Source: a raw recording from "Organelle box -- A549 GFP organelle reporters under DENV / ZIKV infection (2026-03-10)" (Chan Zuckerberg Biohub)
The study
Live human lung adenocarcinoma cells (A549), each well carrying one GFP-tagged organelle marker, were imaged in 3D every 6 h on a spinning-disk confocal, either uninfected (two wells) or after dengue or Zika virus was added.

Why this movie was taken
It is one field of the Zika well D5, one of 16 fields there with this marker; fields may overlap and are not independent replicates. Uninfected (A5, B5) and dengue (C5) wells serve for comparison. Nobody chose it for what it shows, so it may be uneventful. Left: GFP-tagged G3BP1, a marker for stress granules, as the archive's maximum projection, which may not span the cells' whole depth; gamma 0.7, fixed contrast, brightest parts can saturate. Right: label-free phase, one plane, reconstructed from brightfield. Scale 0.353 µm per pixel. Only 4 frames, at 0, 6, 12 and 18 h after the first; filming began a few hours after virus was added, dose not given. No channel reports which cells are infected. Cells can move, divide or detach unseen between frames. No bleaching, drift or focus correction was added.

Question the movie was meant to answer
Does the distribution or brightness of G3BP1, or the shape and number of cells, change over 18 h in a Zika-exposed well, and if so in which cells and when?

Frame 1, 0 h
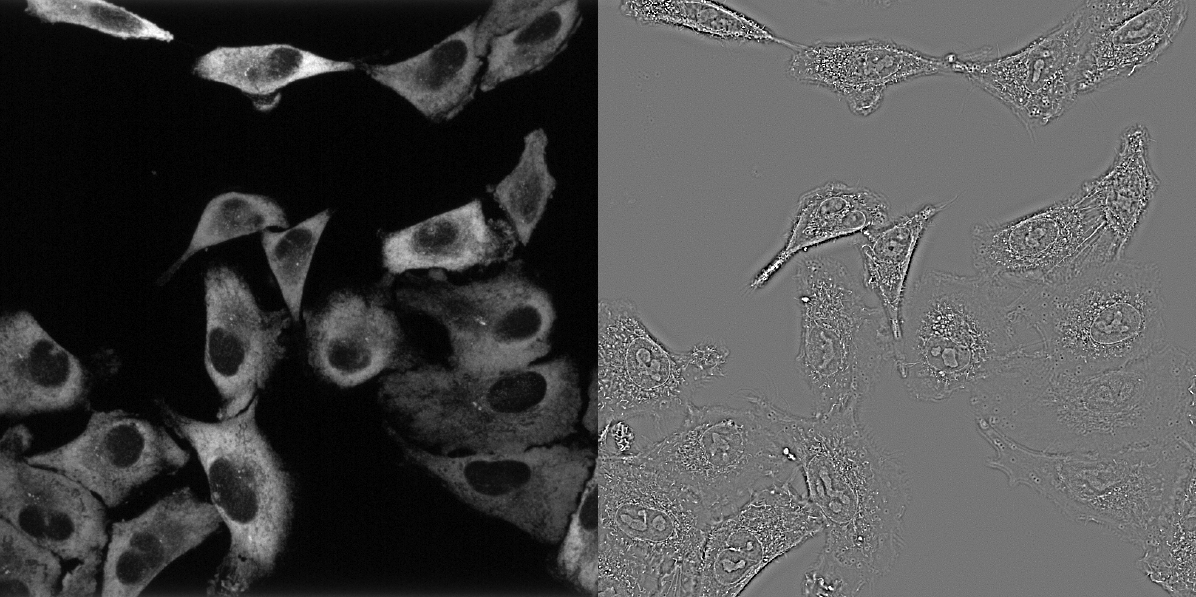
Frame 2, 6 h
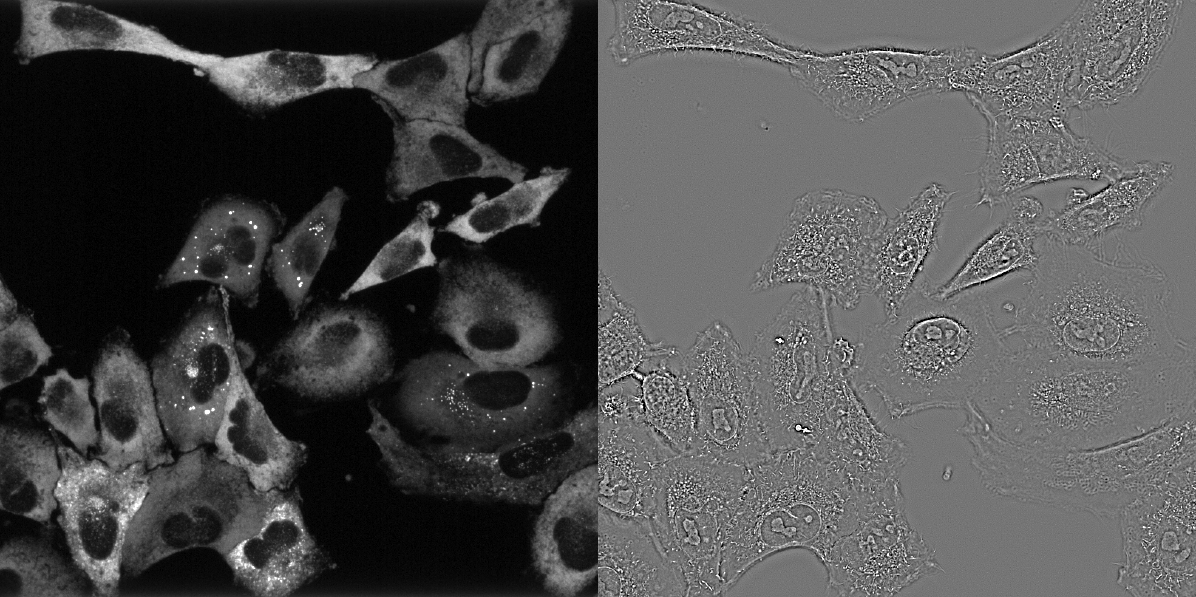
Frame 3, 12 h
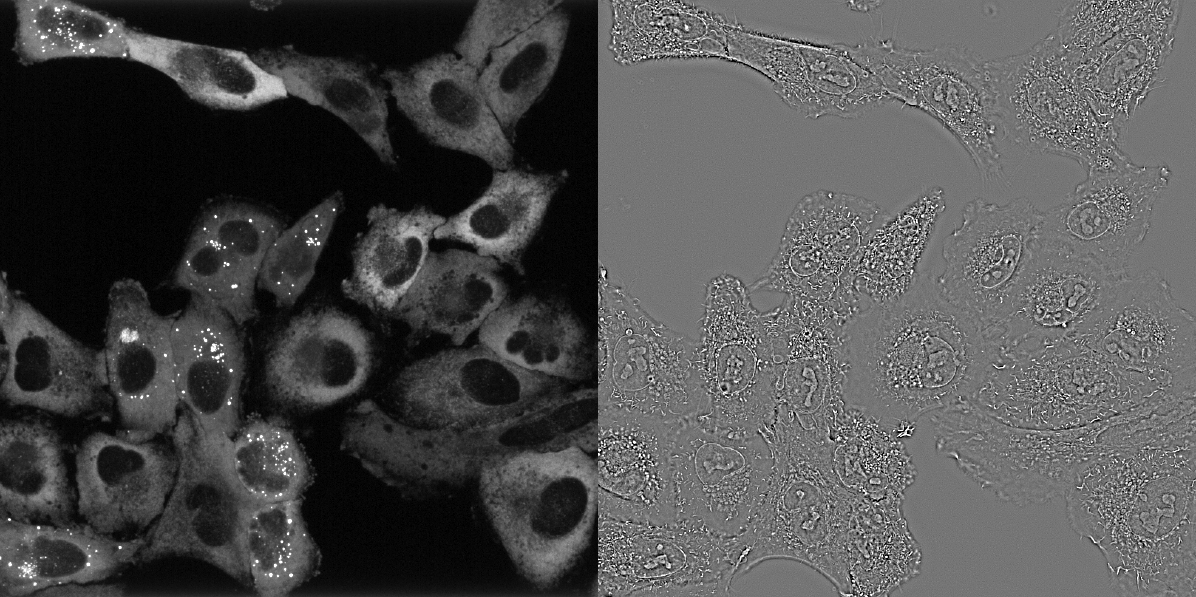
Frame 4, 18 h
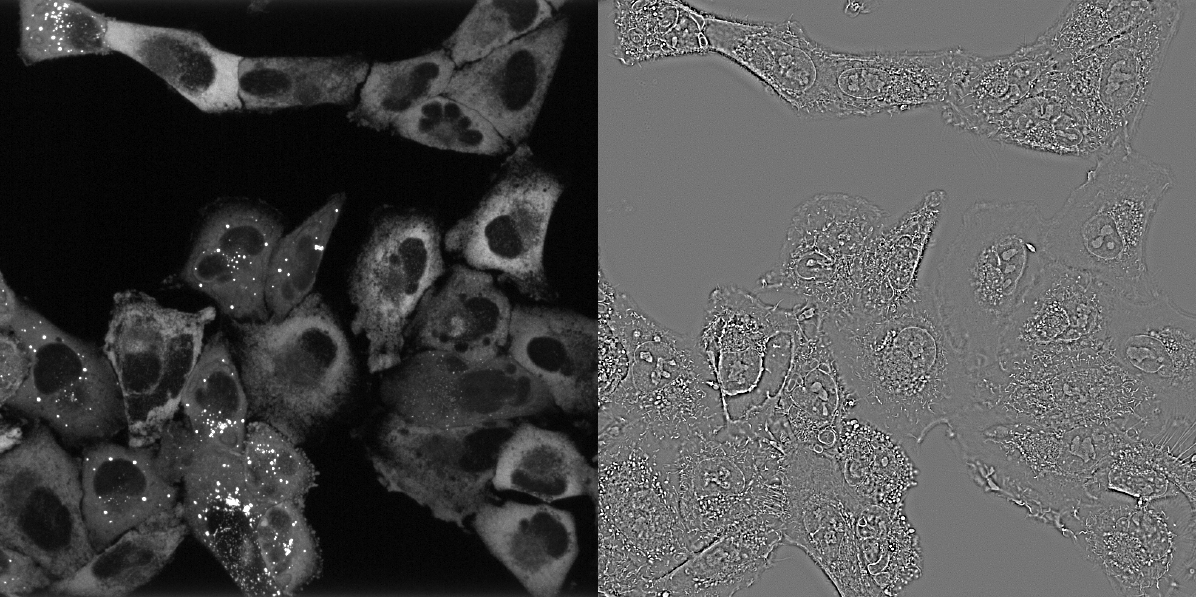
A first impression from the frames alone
A whole-cytoplasm switch from grainy to smooth G3BP1 goes with foci and may come before them. Seen: diffuse cells have a mottled, grainy cytoplasm, whereas cells with foci have a homogeneous and often dimmer one. At 6 h one large lower cell is already smooth and dim with no obvious foci. A smooth cell in about the same place at 12 h is also nearly focus-free, and at 18 h that position holds the coarsest clusters. A lower-left cell that is grainy at 12 h appears to be the one that is smooth with foci at 18 h. Inference: the matrix may change state first, for example by polysome run-off, organelle or ER reorganisation, or depletion of soluble G3BP1, with condensation as a later threshold event. Texture could then flag committed cells before granules show. Identity across 6 h gaps is uncertain, and cell thickness could also change texture.

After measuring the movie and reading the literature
Granule-bearing cells often have smoother G3BP1 between granules
In 19 of 23 tracked steps in which Zika-exposed lung cells gained bright stress-granule-like spots, the G3BP1 protein left between the spots became smoother, usually dimmer too, but nothing shows that smoothing comes first, and image projection could contribute.

The claim that smoothing comes before foci failed the tests that could be run. Cells about to gain foci were no smoother in the frame before (1.00, 23 steps) than in focus-free steps (0.99, 11 steps; p=0.58). Smooth focus-free windows did not build up in Zika fields and were no rarer in uninfected wells. Two results point the other way: the cell that inspired the idea (D) was already smooth at 6 and 12 h in automatic windows, and in the single dengue field such windows became commoner at 18 h. Frames 6 h apart cannot order events that may take minutes. Z-stacks, nuclear-noise controls, and translation, ER and infection markers remain untested.

The weaker claim, that granules and smoothness go together, holds modestly. G3BP1 is normally diffuse and gathers into stress granules when translation stalls. In three fields of one Zika well, cytoplasm between foci had lower fine texture (0.73, 29 cell-frames) than focus-free cells (0.98, 50) or uninfected cells (1.02, 22). Texture fell in 19 of 23 steps in which foci appeared and diffuse signal fell in 20 of 23, against 4 of 11 texture falls in focus-free steps. Four conversions became grainier, and about 20 of 29 focus-bearing cell-frames overlap the uninfected range. Automatic windows with no masked pixels agreed in all three fields (AUC 0.69 to 0.71), but windows near only a few foci were not smoother in two of them. One flat cell was grainy, smooth with foci, grainy when they were gone and smooth when faint foci returned: one reversal, identity inferred.

Projection could have produced part of this. A maximum over more slices gives quieter, smoother pixels; four rounded mitotic-looking cells were smoothest of all, and the pixel-noise band separated best. A lag-2 covariance test, less sensitive to such noise, was null in the regions (11 of 23 paired falls) and marginal in looser Zika windows. Against thickness, cells dimmed and phase texture was unchanged, but phase is a single plane.

The likely reading is that the pool outside granules loses structure as granules form; the cause is inference. Polysome run-off is possible, but an A549 study reports translation arrest with dengue 4 and not Zika. The archive has no paper. The nearest opened paper, on Zika and G3BP1 in fixed Huh7 cells, reports relocalisation to replication sites; texture of the remaining G3BP1 was not found there or in ten searches.

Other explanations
1. Thickness plus maximum projection, about 30%: taking the maximum over more in-cell slices gives smoother, quieter pixels, so projection could have produced part or all of it. For: rounded mitotic-looking cells (n=4) are the smoothest (0.67; pixel noise 0.63, focus cells 0.77), and the pixel band separates best (AUC 0.87). Against: cells dim in 20 of 23 steps, phase texture is unchanged (one plane, so a weak test), and the spread cell G also smooths. Not excluded; needs z-stacks.
2. Texture precedes foci, about 15%: for, cell D (1 cell), already smooth in windows at 6 and 12 h with no further smoothing at conversion. In the one dengue field, smooth focus-free windows rose to 0.45 at 18 h (0.33, 0.09, 0.27, 0.45), which could also fit smoothing without foci. Against: converters not pre-smoothed (p=0.58); the same fraction stayed flat in Zika (0.15, 0.15, 0.14, 0.16) and was no lower in uninfected fields (0.15, 0.20, 0.19, 0.25).
3. Masking or ROI bias, about 5 to 10%: focus ROIs had 14% of pixels masked against 2%, and ROIs were not blind. Against: automatic windows with no masked pixels agree.
4. Intensity, gamma or shot noise, about 5%: dimmer should look noisier; the effect survives intensity correction.
5. Expression differences, about 5%: dim smooth cells without foci exist in controls, and uninfected well B5 windows are somewhat smoother than A5 (0.92 vs 1.04). Paired falls argue against this alone.

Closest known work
Nearest: PMC6613768 (opened at keyword passages): Zika in Huh7, fixed cells; G3BP1 diffuse in mock and colocalising with dsRNA in infected cells; arsenite-induced granules blocked. Same: Zika redistributes G3BP1. Differs: no live imaging; no texture of the remaining pool in the passages read. Left as new: finer-scale smoothing and dimming of G3BP1 between foci, in tracked live cells, one reversing.
PMC10653888 (opened at passages): Zika and dengue 4 in A549; PKR-dependent eIF2alpha phosphorylation after 12 h, peaking at 24 h; abstract: translation arrest only with dengue 4. Same cells and viruses, plausible trigger. Differs: no G3BP1 texture; its result counts against polysome run-off under Zika.
PMC5225315 (opened at passages): dengue/Zika repress translation with polysome loss yet suppress stress granules. Differs: bulk assays, no texture.
PMC10824102 (opened at passages): live G3BP1-GFP; granules start about 6 min after arsenite. Differs: drug stress, no dilute-pool texture in passages read.
PMC13361221 (abstract only): nascent G3BP1-RNA assemblies in vitro, not cells.
Oscillating granules in hepatitis C are recalled from memory only; searches did not return that paper.

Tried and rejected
Blind windows without nucleus and edge exclusion gave diluted and partly absent differences. Lag-2 covariance was null in ROIs and marginal in looser Zika windows. DoG skewness did not differ clearly (p=0.08). First uninfected ROIs fell partly on nuclei and edges and were replaced before measurement. Six misplaced or suspect ROI entries (P- 12 h, w-, m'-, t- 6 h, N- 12 h, dim? 12 h) were dropped after the first table was seen; F vs n was already p=0.004 before the drop, but F vs uninfected was then only p=0.07 (uncorrected), 0.004 after correction. Automatic re-measurement of tracked pairs left 1 focus-gain pair (cell D), which barely changed (0.72 to 0.68) and whose pixel noise rose (0.67 to 0.82), so it cannot confirm the 19 of 23. A folder of unknown label (other8) was included in an early table but not used as evidence. The fraction of G3BP1 held in granules was not computed because foci saturate.

